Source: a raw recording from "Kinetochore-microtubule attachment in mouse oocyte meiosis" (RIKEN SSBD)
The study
The authors ask how the stability of attachments between kinetochores and microtubules is controlled during meiosis I, considering Aurora B/C kinase, PP2A-B56 phosphatase, Cdk1 and BubR1 phosphorylation.

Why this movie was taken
It is one of a set of oocytes expressing mEGFP-BubR1, either wild type or a mutant (the archive names 3A). Which form this oocyte had is not recorded; the "CAD" in the file name is not explained. Left panel: confocal fluorescence, a maximum projection of 17 planes 1.5 µm apart, with mEGFP-BubR1 in green and H2B-mCherry (chromosomes) in magenta. Right panel: transmitted light, middle plane only. Each field is about 30 µm wide (0.068 µm per pixel). There are 62 frames about 15 min apart, from 0 to 913.6 min; the stage at time 0 is not recorded and no treatment is stated. Fourteen frames are missing and black. Whole-field jumps are probably re-centring. Images are smoothed, contrast is fixed per channel for this movie, bleaching is uncorrected, and weak green may be mostly background. Projection hides depth.

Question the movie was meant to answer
Where is the BubR1 signal over time, and how do the chromosomes behave in an oocyte expressing this form of BubR1?

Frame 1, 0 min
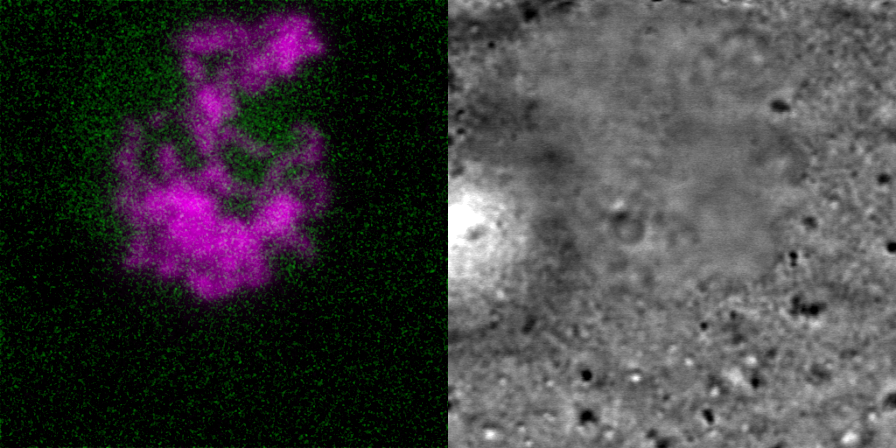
This is a mouse oocyte in meiosis I, when homologous chromosomes held together as 20 bivalents must attach to a spindle that assembles without centrosomes. In normal oocytes, kinetochore-microtubule attachments are unstable at first and stabilise over several hours. Aurora B/C phosphorylates outer kinetochore proteins and weakens their grip, while PP2A-B56, recruited by phosphorylated BubR1, opposes it. BubR1 also serves the spindle checkpoint. The experiment follows mEGFP-BubR1 against H2B-mCherry chromosomes to ask where this BubR1 form goes and whether the chromosomes align and segregate; whether it can recruit the phosphatase is not recorded.

The oocyte is probably close to nuclear envelope breakdown. Its chromatin is still loosely spread over roughly 14 by 19 µm, in blurred clumps and strands around chromatin-poor gaps, with no separate bivalents or metaphase plate. Transmitted light shows a smooth, granule-poor zone without a crisp envelope or obvious nucleolus, which suits a germinal vesicle that is dissolving or just dissolved, though a single plane could miss an envelope. BubR1 shows no distinct kinetochore foci. Its faint haze is slightly stronger in and beside the chromatin gaps, perhaps a soluble nuclear pool, but so weak a signal may be largely background.

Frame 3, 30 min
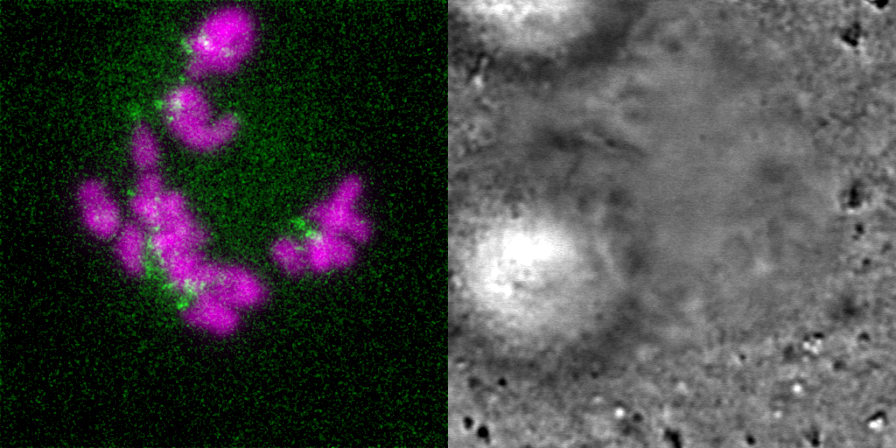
The chromosomes are condensing into compact bodies while BubR1 loads onto kinetochores, so the oocyte is now probably in early prometaphase I, just after envelope breakdown. By 15 min the chromatin strands had drawn into thicker clumps carrying the first faint BubR1 foci. By 30 min H2B marks smooth-edged rods, ovals and a curved body, some probably single bivalents, others still clustered.

BubR1 foci are now more numerous and brighter, and several protrude past the chromatin edge, as expected for outer kinetochores. This BubR1 form can therefore reach kinetochores, where, in other work, Mps1-Bub1 signalling recruits it when attachment is absent or immature. Whether it brings PP2A-B56 cannot be seen.

The chromosomes form an open arc about 20 µm across around a chromatin-poor centre holding faint BubR1 haze. Microtubules growing there may be pushing them outward, but tubulin is unlabelled, and they may simply retain their old nuclear arrangement.

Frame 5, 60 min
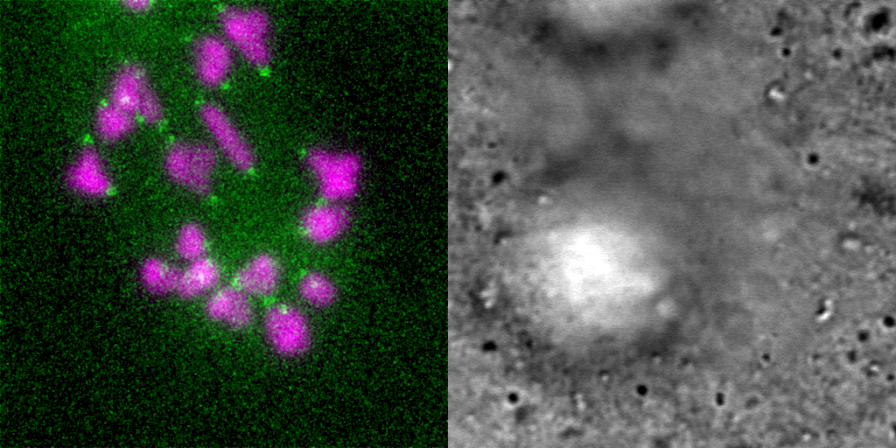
The condensed chromatin is resolving into individual bivalents as the oocyte moves through prometaphase I. The large clumps have mostly split by 45 min, and by 60 min some 15 H2B bodies lie apart, a few probably still overlapping pairs. They form a loose ring around a chromosome-poor centre, with no plate.

BubR1 now sits as small, discrete foci at chromosome tips, replacing the crowded clusters seen at 30 min. One slender bivalent, about 5 µm long, has a focus at each end, the geometry expected when homologous kinetochores face opposite ways. Microtubules may be pulling it taut, but its shape could also reflect crossover position, and BubR1 at both ends does not show stable attachment. Retained BubR1 does fit kinetochores that are still immaturely attached.

Diffuse BubR1 has risen mainly among the chromosomes, perhaps reflecting accumulating protein or enrichment around a forming spindle. The persistent ring favours outward microtubule pushing somewhat, but does not prove it.

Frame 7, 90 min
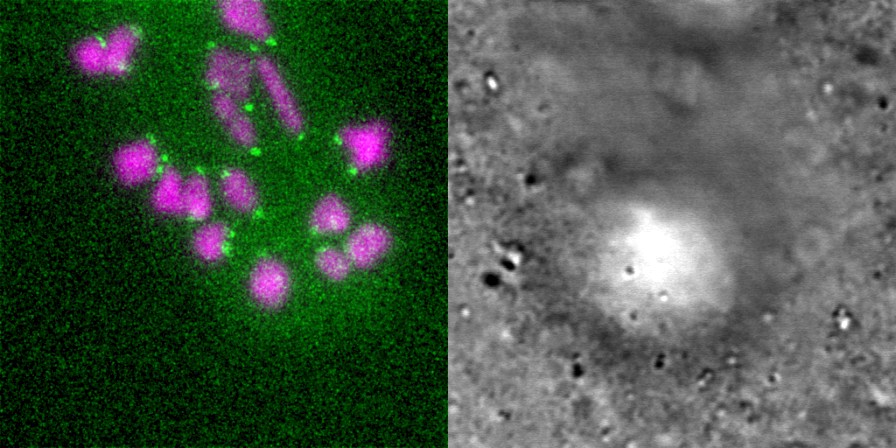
The bivalents keep many of their kinetochores facing the middle of the ring, which suggests they are engaging a microtubule mass there, although tubulin is unlabelled. About 70% of the BubR1 foci on outer bivalents lie on the inward side, with chromosome arms outside. A similar share already did so at 45 min, so this is a maintained arrangement rather than a new turn. One rounded bivalent has two foci side by side, and an angular one has foci at two inward-facing corners. If each pair belongs to one bivalent, its homologous kinetochores are not yet stretched toward opposite poles. In other work, chromosomes of mouse oocytes gather along the surface of a round spindle into such a prometaphase belt before spindle elongation stretches them (PMC12457643).

Near the top of the ring, at least two slender bivalents lie almost parallel, with BubR1 at their tips. They may share a spindle axis, but the one seen at 60 min has hardly lengthened.

BubR1 foci are sharper and some are brighter, so kinetochores probably still lack mature attachments. Diffuse BubR1 has also risen, so continued expression may contribute. No plate has formed, and some chromosomes may lie outside the field.

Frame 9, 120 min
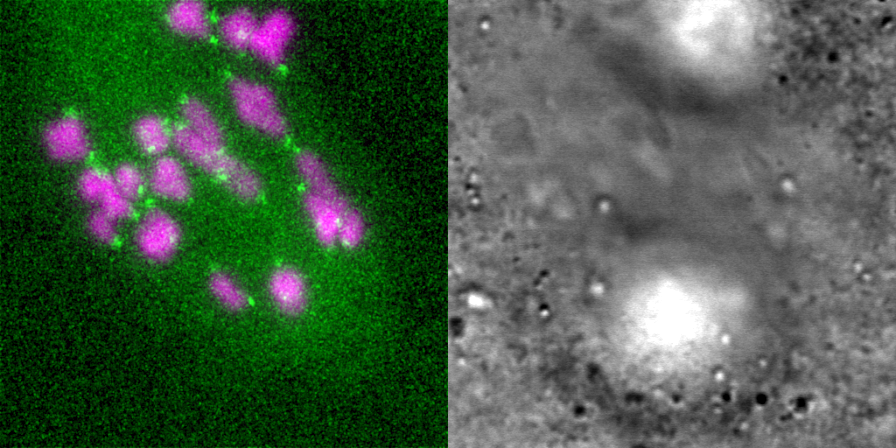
The bivalents are still rearranging on the forming spindle, and more of them are probably coming under tension from opposite sides, though none has settled on a plate. The large bivalent in the upper part of the group is tapered, with BubR1 foci just beyond both ends, about 5-6 µm apart, as if its homologous kinetochores were being pulled apart. Several other elongated bivalents slant the same way, favouring a common spindle axis. The rounded bivalent at the outer edge also has foci on nearly opposite sides, whereas the crowded cluster beside it cannot be paired.

The ring is now irregular, with some chromosomes overlying its interior, though projection could place them there. BubR1 persists at many kinetochores, so attachments are probably still immature. Its diffuse signal has risen and broadened beyond the chromosomes, roughly across the organelle-poor zone, suggesting more expression or enrichment around the spindle. About 17 H2B bodies are visible, some overlapping.

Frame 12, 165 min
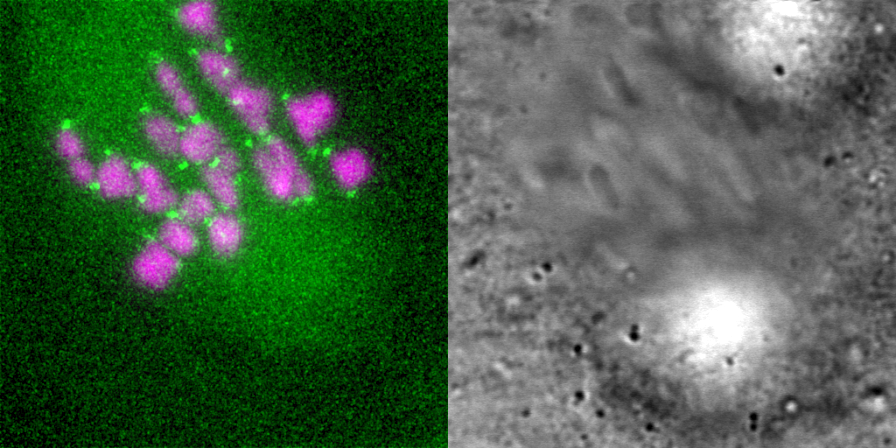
The bivalents have left their ring and are congressing into a broad, loose band, a step toward metaphase I on a spindle that is becoming bipolar. By 135 min the ring has largely closed, and the chromosome-poor lower side of the group holds mainly diffuse BubR1. Over the next 30 min the change is slower, as more elongated bivalents become parallel. One slender bivalent has BubR1 at both ends, about 5 µm apart, along this shared axis, so homologous kinetochores are probably being pulled apart.

Transmitted light now shows parallel streaks at the same angle in the organelle-poor zone; these could be bivalents, spindle fibres or both. Diffuse BubR1 flanks the band on both sides along this axis, suggesting enrichment in the spindle region, though organelle exclusion or continued expression could also contribute.

No tight plate exists: the bivalents remain staggered, with one still well apart at the upper edge. Bright BubR1 foci persist even on aligned bivalents, so alignment has not been accompanied by BubR1 loss.

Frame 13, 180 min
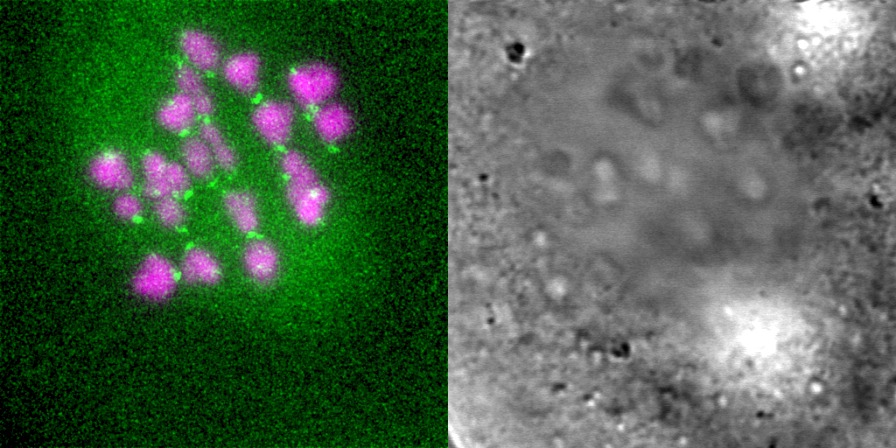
The spindle is tilting toward the viewing axis, which probably explains why the bivalents have spread apart in projection instead of tightening into a plate. The diffuse BubR1 zone has shortened along the shared axis from about 28 to 22 µm while its width has hardly changed, as expected if the spindle is foreshortened. The group spans about the same distance as before, but its interior has opened, and three bivalents on its lower edge now lie apart from the rest. Fewer bivalents look stretched. Many are rounded, although two or three slender ones still slant along the earlier axis.

Lost tension could also round the bivalents, as expected while Aurora B/C is destabilising attachments, but it would not by itself shorten the BubR1 zone. The parallel streaks in transmitted light have given way to round bodies that coincide with H2B, so those streaks were probably mostly bivalents rather than fibres, now seen nearer end-on.

BubR1 remains bright at many kinetochores. Several rounded bivalents show one obvious focus on one side, but a partner could be hidden. The 165 min band is therefore not shown to have broken up, and neither its alignment nor its attachments can be judged from this angle.

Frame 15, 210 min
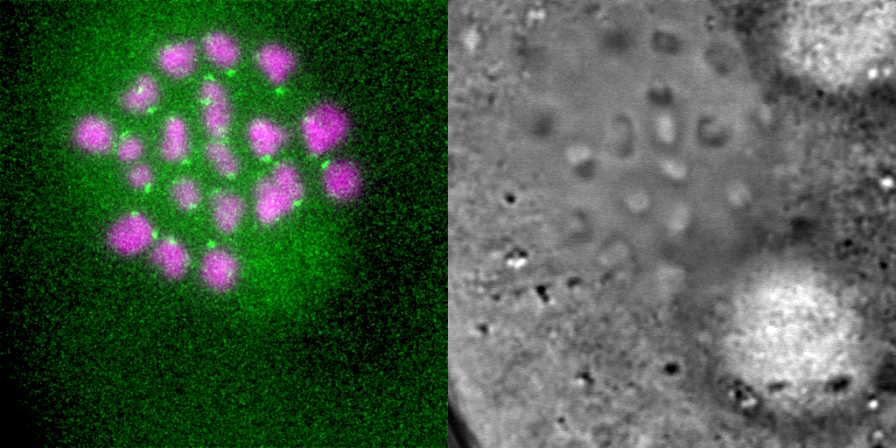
The spindle keeps turning end-on, so the bivalents spread into an evenly spaced rosette rather than gathering into an edge-on plate. The diffuse BubR1 zone has become rounder still, about 21 by 14 µm, which supports tilting over scattering of the chromosomes. Some crowded pairs have parted by 195 min, and by 210 min about 20 bodies can be counted if the one remaining overlap is two bivalents. That matches the full set, so there is no sign that homologues have separated early.

Many of the rounded outer bivalents carry their clear BubR1 focus on the inward side, with arms outside, while most slender ones lie in the interior. This suits kinetochores engaging a central microtubule mass, either a ball-shaped spindle or a belt seen nearly end-on. Transmitted light shows the central bivalents mostly bright and several outer ones dark, perhaps because they lie at different depths.

BubR1 persists at kinetochores. Some foci look weaker, but not consistently enough to show unloading, and mature attachment remains unproven.

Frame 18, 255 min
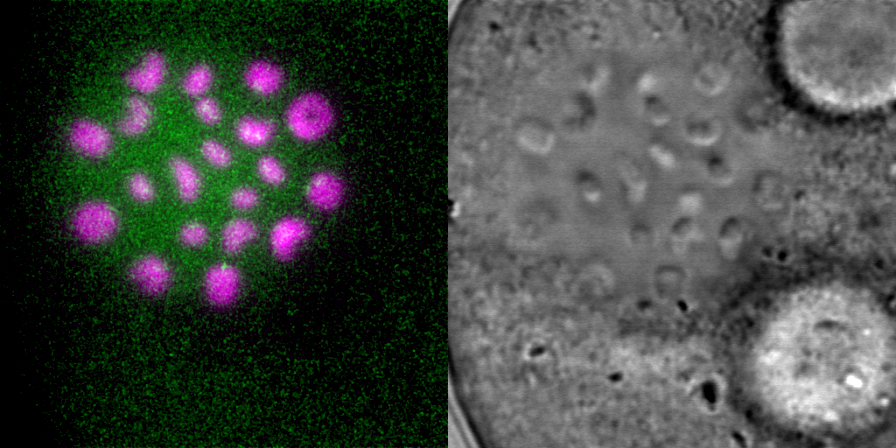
BubR1 is leaving the kinetochores while the bivalents remain in their open rosette. At 225 min about 30 distinct foci still sat beside the bivalents. By 255 min only about a dozen remain, most of them weak, with the clearest on the inward side of a lower bivalent. Stabilising attachments would explain this, since in other work kinetochores lose BubR1 as they acquire microtubules, but biorientation is not shown.

Diffuse BubR1 has also dropped across the whole field, leaving haze mainly among the chromosomes. Lower BubR1 levels, weaker detection or changed focus could therefore contribute, although H2B remains bright, so the fluorescence has not faded generally.

H2B now resolves 20 separate bodies, the full set of bivalents, so homologues have not segregated. One outer bivalent has a paler centre, possibly a ring bivalent viewed along its axis. The rosette, about 18 µm across, could be a loose plate seen end-on or a still unaligned array. The haze around it is now almost round, about 16 by 15 µm, which favours the end-on view.

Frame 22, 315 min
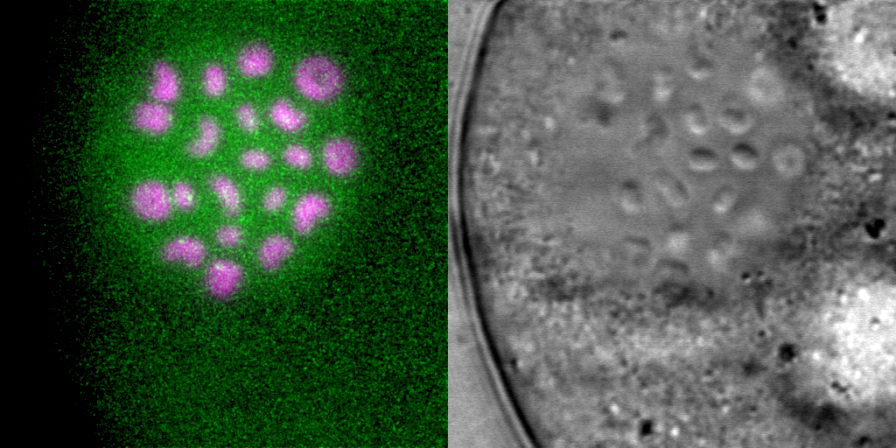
The bivalents hold their rosette, with the outer ones on the side nearest the cortex lying closer to the rest at 315 min. The rosette's width is almost unchanged at 270 min, then falls from about 18 to 15-16 µm, while the opposite edge holds its position relative to the cortex and the height stays about 17 µm. Spindle forces may be gathering these few bivalents, but a slight tilt could equally narrow the projection, so lasting compaction is not shown.

All 20 bivalents remain separate, mostly with the same neighbours, the smaller ones inside and the larger ones outside. This persistent pattern, surrounded by a nearly round BubR1 haze, resembles a metaphase plate seen end-on rather than an unaligned array, but depth is needed to prove it. Anaphase has not begun.

BubR1 continues to leave the kinetochores: about a dozen weak foci are evident at 270 min and only about six at 315 min. Diffuse BubR1 has recovered from its 255 min dip without bright foci returning, so the loss of foci is not just poor detection in one frame. This supports reduced kinetochore binding, probably as attachments mature, although the brighter haze could mask weak foci.

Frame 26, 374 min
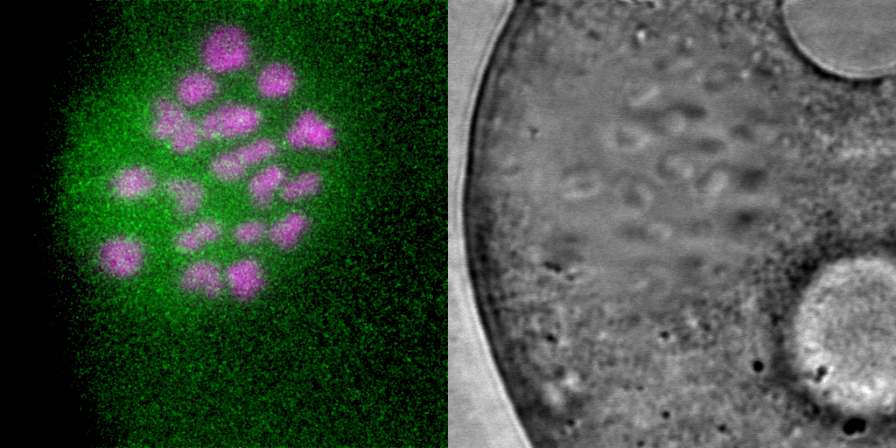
The bivalents are rearranging together, most simply because the spindle is tilting out of its end-on view, with one end swinging toward the cortex. The rosette changes little in the first 15 min, though it is again about 18 µm wide, but by 374 min several interior bivalents look longer and roughly parallel along a slant pointing toward the cortex, and formerly separate neighbours overlap. Diffuse BubR1 now reaches further on the cortical side, and the organelle-poor zone in transmitted light also extends nearer the cell edge. Actin-driven spindle migration could do this, but neither actin nor tubulin is labelled, and a loose plate losing order is not excluded.

Two bivalents lie apart on the cortical side, so either they are misaligned or the tilt exposes depth.

At least 19 bodies are countable, 20 if one broad one is a pair, without homologue segregation. One outer bivalent has a clear BubR1 focus at 329 min; by 374 min only faint specks remain, so kinetochore BubR1 stays low.

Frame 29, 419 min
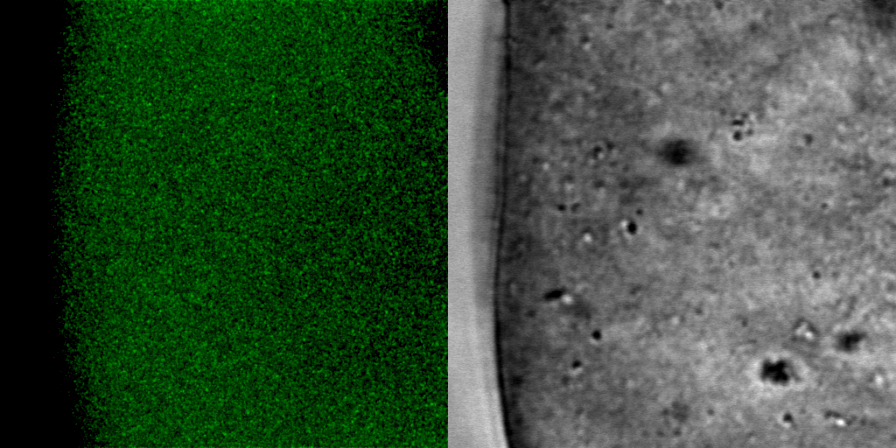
The oocyte is still in meiosis I at 389 min, but the spindle is outside the imaged volume by 419 min, so its latest state is unknown. H2B-labelled chromosomes disappear all at once, and transmitted light shows granular cytoplasm with neither the organelle-poor spindle zone nor the neighbouring large round structures. This fits a shift in field or depth much better than chromosome loss or anaphase.

At 389 min the bivalents keep much the same neighbours, with two still apart on the cortical side, so the suspected tilting has not gone much further. Some overlapping bodies have parted, and one slender body is replaced by two small ones about 2 µm apart. This could be a stretched bivalent or early separation, but with roughly 20-22 bodies partly overlapping, neither is established. There is no coordinated segregation.

BubR1 still surrounds the chromosomes without bright kinetochore foci at 389 min. The even signal at 419 min shows only a diffuse cytoplasmic pool plus background, and cannot be read as BubR1 leaving the spindle.

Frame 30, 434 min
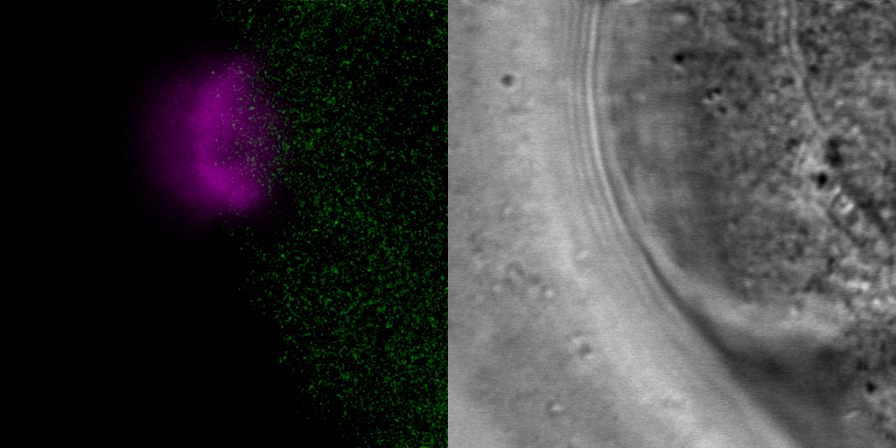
The oocyte has probably entered late anaphase or telophase I, although the chromatin is too blurred to be sure. H2B signal has returned as a single curved crescent about 10 µm long, with no separable bivalents, where the 389 min array covered about 18 µm in 20 or so bodies. Other oocytes of this set pack each chromosome set into just such a crescent soon after homologues part. Here it lies at the cell margin, mostly beyond the edge of the diffuse BubR1, where transmitted light shows a smooth, granule-poor region between the curved outer boundary and the granular cytoplasm, as expected for chromatin in a forming polar body.

That reading requires an anaphase unseen since 389 min, and no second chromosome mass or cleavage furrow is evident. The field and probably its depth have shifted again, so crowded bivalents of a spindle near the cortex, out of focus, remain possible, as does chromatin from outside this oocyte.

BubR1 shows no kinetochore foci, but chromatin this blurred could not reveal them. Its weaker diffuse signal could simply reflect imaging at the cell's edge, so a fall in BubR1 is not established.

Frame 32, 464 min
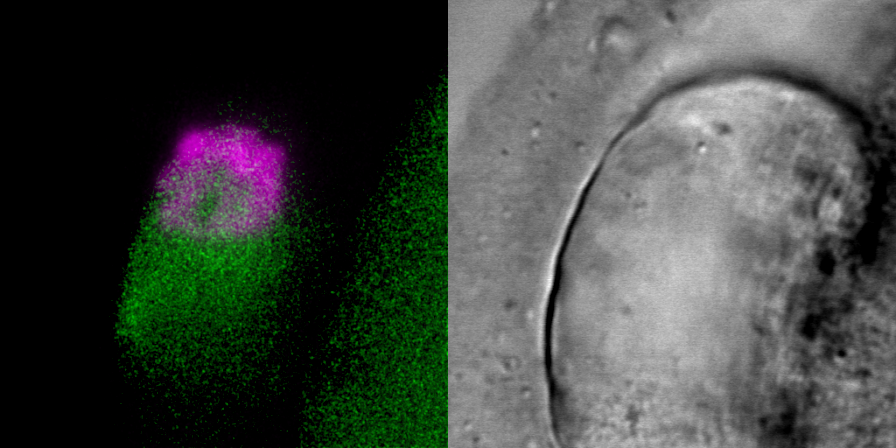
The oocyte has probably completed anaphase I and is extruding, or has just extruded, its first polar body. By 449 min a BubR1-poor gap separates a lobe containing H2B chromatin from the main cytoplasm, and by 464 min transmitted light shows this lobe as rounded and smooth, at least 25 µm long, with a dark cleft beside the granular oocyte. Actomyosin contraction would normally pinch off such a lobe, but neither a ring nor final abscission is visible.

Its chromatin forms a compact cap or cup about 8-9 µm across, without separable chromosomes, as expected for a clustered homologue set. The sister set is not in view, so correct segregation is unproven, and a protrusion holding all the chromosomes remains possible.

Diffuse BubR1 fills the rest of the lobe without clear kinetochore foci. Its brightening, and H2B's, probably reflects better focus. If segregation occurred, anaphase began unseen, probably between 389 and 434 min, when the chromatin was already a compact crescent.

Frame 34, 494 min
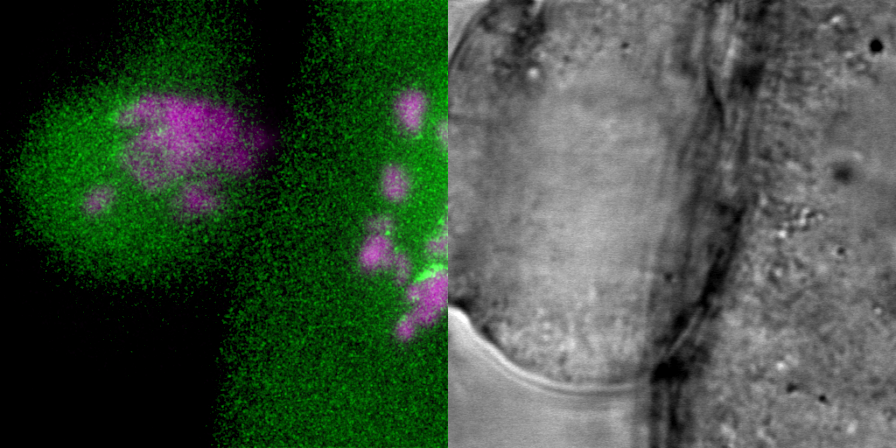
The oocyte has very probably divided its chromosomes between itself and a first polar body: H2B now marks chromatin on both sides of the BubR1-poor boundary. This answers my 464 min concern that the lobe might hold everything, although an equal split cannot be checked because the oocyte's group runs out of the field.

In the polar body, the chromatin forms a compact mass at 479 min; by 494 min it is accompanied by two small separate bodies, perhaps chromosomes coming loose or only now brought into view. A dark cleft separates lobe and oocyte, but final abscission is not resolved.

In the oocyte, several condensed chromosomes are scattered over about 15 µm rather than gathered into a plate. They may be entering prometaphase II, or some may have been left behind in anaphase. BubR1 is strongly concentrated in a short patch beside one cluster, possibly crowded kinetochores lacking mature attachment; an aggregate or spindle-associated pool is also possible. These chromosomes were outside earlier views, so when this BubR1 accumulated is unknown.

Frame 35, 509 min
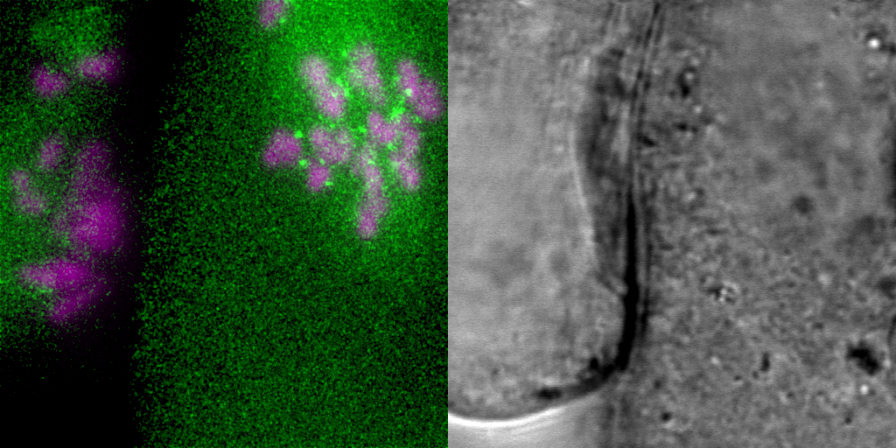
The oocyte's chromosomes are in an arrangement that fits prometaphase II: about 12-14 H2B bodies, some overlapping, form an open group roughly 12 µm across, with one more apart at the field edge. BubR1 is clearly at kinetochores again, as many small foci beside the chromosomes. This makes crowded kinetochores the likeliest source of the 494 min patch, rather than an aggregate. In other work, BubR1 returns when meiosis II kinetochores lack mature attachments. Several outer chromosomes carry their foci on the inward side, suggesting engagement with microtubules forming at the centre, although tubulin is unlabelled. Diffuse BubR1 is also enriched around the group, where transmitted light shows a granule-poor zone, probably the spindle region.

The polar body's chromatin is now spread along at least 18 µm in several clumps, so it is probably loosening, though changed focus may expose more of it. Because the field has shifted and chromosomes overlap or leave it, neither individual movements nor an equal split can be judged.

